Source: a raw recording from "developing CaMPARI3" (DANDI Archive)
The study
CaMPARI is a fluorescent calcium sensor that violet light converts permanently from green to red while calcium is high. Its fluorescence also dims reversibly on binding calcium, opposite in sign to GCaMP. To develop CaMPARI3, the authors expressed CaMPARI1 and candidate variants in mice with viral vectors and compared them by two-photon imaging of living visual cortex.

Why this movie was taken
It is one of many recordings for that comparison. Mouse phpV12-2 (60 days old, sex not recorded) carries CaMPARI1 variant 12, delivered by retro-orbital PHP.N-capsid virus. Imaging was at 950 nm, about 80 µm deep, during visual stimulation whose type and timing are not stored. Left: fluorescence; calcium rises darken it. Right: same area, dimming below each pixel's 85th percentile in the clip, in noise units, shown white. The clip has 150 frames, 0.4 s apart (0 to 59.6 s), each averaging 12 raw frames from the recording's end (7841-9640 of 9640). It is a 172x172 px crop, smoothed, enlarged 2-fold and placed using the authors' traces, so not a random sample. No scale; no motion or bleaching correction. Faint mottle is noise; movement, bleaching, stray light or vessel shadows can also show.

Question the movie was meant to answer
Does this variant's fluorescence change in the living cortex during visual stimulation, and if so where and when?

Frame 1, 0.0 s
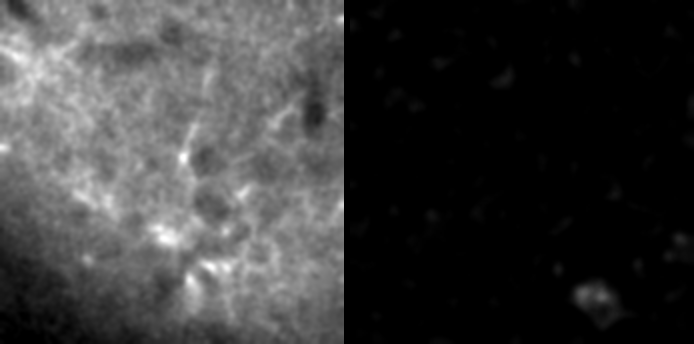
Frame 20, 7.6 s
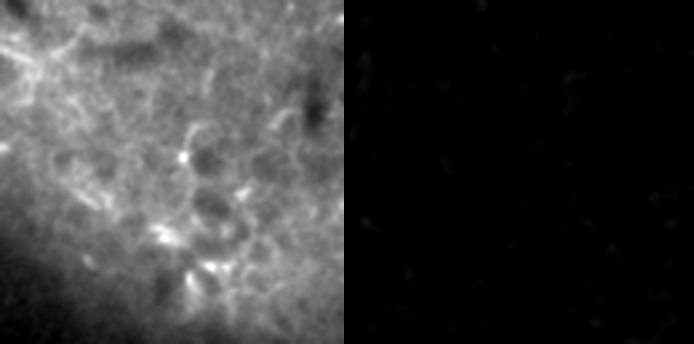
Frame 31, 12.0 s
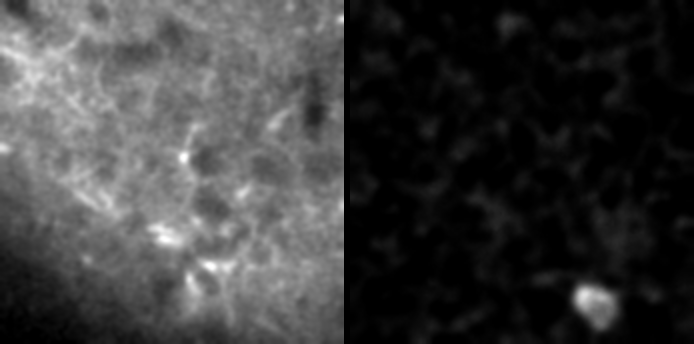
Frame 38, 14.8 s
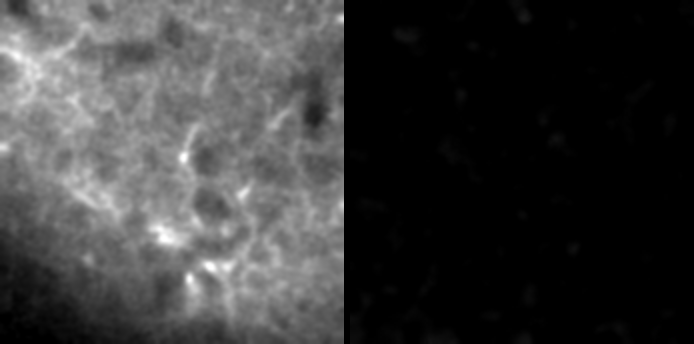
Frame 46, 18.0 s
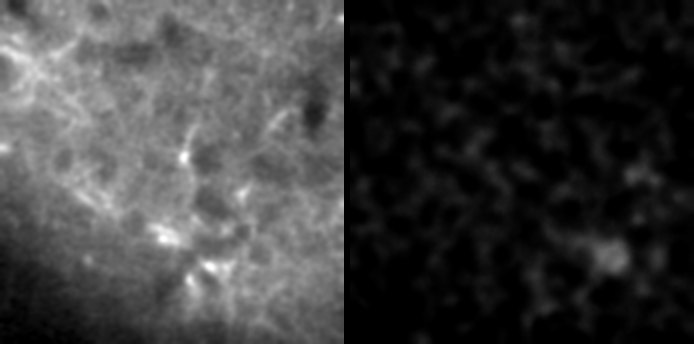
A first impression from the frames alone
The lower neuron's response shape repeats about 32 s later: single peak then double peak, twice. Frames and notes: one peak near 1.2-1.6 s, then a double peak at about 8.8 and 12.0 s; later one peak near 33.6 s, then a double peak at about 40.8-41.6 and 43.6 s. Both the order and the time course recur at a lag near 32 s, i.e. four 8 s cycles. Inference: this is more specific than an 8 s rhythm. If eight grating directions were shown in order at 8 s each, opposite directions (same orientation) would be 32 s apart, so an orientation-tuned cell with weak direction preference would repeat this way. A four-stimulus loop would do the same. Stimulus type and order are not stored, and only two repeats are visible.

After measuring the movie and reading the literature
One neuron's response pattern repeats after 32 seconds
In one of two active visual-cortex neurons in this clip, a single dip followed by a double dip came back once, 32 seconds later, which would fit an orientation-tuned cell shown a standard set of moving gratings, but the stimulus was not stored and nothing else we measured repeated this way.

The deciding test could not be run: this cell's full recording and stimulus log are not available here. The indirect test went against a general claim: 0 of 5 other movies, and only 1 of 2 active cells in this clip, show the 32 s repeat.

Within that one cell the pattern is real. Its fluorescence dips by 10.2% at 1.2 s, then twice (8.0% at 8.8 s, 7.4% at 12.0 s), is quiet for two 8 s epochs, and repeats: 10.3% at 33.6 s, then 7.0% and 6.7% at 41.2 and 43.6 s. Matched epochs correlate at 0.95 and 0.97, crossed ones at 0.62-0.70. A common shape plus measured noise never produced that separation in 5000 simulations. The double hump survives with and without background subtraction.

Processing is unlikely to have made it. Twelve-frame averaging (0.4 s) and 0.40 s smoothing are much shorter than the 2.4-3.2 s hump spacing; the soma is not saturated in the left panel; motion and repeated frames are excluded. Excerpting matters more: the crop and clip were chosen to include a clear dip, the first response is cut at the start, and only one repeat fits. Single-plane imaging cannot fully exclude overlapping processes.

Chance is not negligible. Four active epochs out of eight fall four apart in 6 of 70 arrangements (0.086); with shapes, 12 of 420 (0.029); shuffling gives 0.014. Shape matching alone has chance one in three, and hump spacing differs between repeats.

An orientation-tuned neuron with weak direction preference, shown eight directions in angular order, remains the leading explanation at about 50%. A sensor-development paper describes 4 s blank plus 4 s grating, eight directions, five trials, 320 s (PMC4846379), and a CaMPARI1 paper at 950 nm used eight directions with 4 s gratings (PMC9871923). The recording's 9640 frames at 30 Hz last 321.3 s. Protocol identity, order, tuning and spiking are all inferred.

Evidence against includes the upper neuron, whose responses of 9.0 and 7.6% were followed four epochs later by 2.2 and 5.6%, with p=0.16 for a repeat; its last rise is off the 8 s grid; phases vary across movies. Mouse phpV13-4 comes nearest, 0.69-0.72 at 32 s, but is higher near 41 s.

Dimming of tuned CaMPARI1 neurons to eight gratings is already published. What is left is one recurrence in one cell, useful mainly as a hint about an unstored stimulus.

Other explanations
1. Randomised or other direction order, with this arrangement by chance: ~25%. For: chance 0.014-0.086 is not small for a post hoc pick; nothing else repeats. Against: shape and amplitude match closely.
2. Four-stimulus loop, or identical stimuli 32 s apart: ~13%. Same prediction for this cell. Against: upper cell's 9.0% in epoch 2 becomes 2.2% in epoch 6; comparable printed protocols use eight directions.
3. Spontaneous or state-related activity: ~10%. For: the trace near other cells also fluctuates, background peaks coincide with some dips (8.4, 12.0, 43.6 s). Against: lower-cell 3.5% crossings at 7.99, 32.10, 40.17 s lie within 0.2 s of an 8 s grid, though that threshold was chosen afterwards.
4. Motion, splice, bleaching or shared neuropil: ~2%. Against: shift at most 0.05 px, no repeated noise, shape kept after background subtraction.

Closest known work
Nearest: PMC9871923 (opened, passages read): CaMPARI1 in mouse V1, 950 nm, eight directions, 4 s + 4 or 8 s gray, five repeats; tuned and oriented cells dim. Differs: local rather than systemic virus, not variant 12; passages read do not describe a 32 s recurrence or hump shapes. Left as new: only the one recurrence in this cell, with no new principle.
PMC4846379 (opened, passages read): 4 s blank + 4 s grating, eight directions, 320 s; transients stable across trials and tuned to orientation. Red sensors.
PMC6202339 (opened, passages read): CaMPARI2 traces to eight directions, 4 s + 8 s blank (12 s epochs).
PMC10570384 (opened, passages read): drifting gratings in eight directions, 4 s + 8 s for photoconversion, 4 s + 4 s for jGCaMP7s; PHP.N CaMPARI2 vector.
PMC5039332 (search abstract only): orientation tuning in mouse V1.

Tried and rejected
A common stimulus clock across recordings: onset times predicted from the main clip's raw frame index were not consistently matched; rise phases modulo 8 s range from about 3.6 to 6.1 s, and two spots in 79891 show no 8 s preference. Recording start offsets could explain some, not shown.
Strict period of four epochs elsewhere: not found. Epoch-level r of 0.78-0.86 in 78852 and 0.43-0.66 in 78828 each rest on four pairs; in 78852 the large event (12.2%) was followed by 2.5-2.7% four epochs later, and 78828's raw lag-32 s correlation is -0.43, so neither was counted.
Period of four in the upper neuron: shuffle p=0.16.
PMC3777791 is not in the open collection. Searches for a CaMPARI3 paper and for bimodal grating time courses found nothing closer.

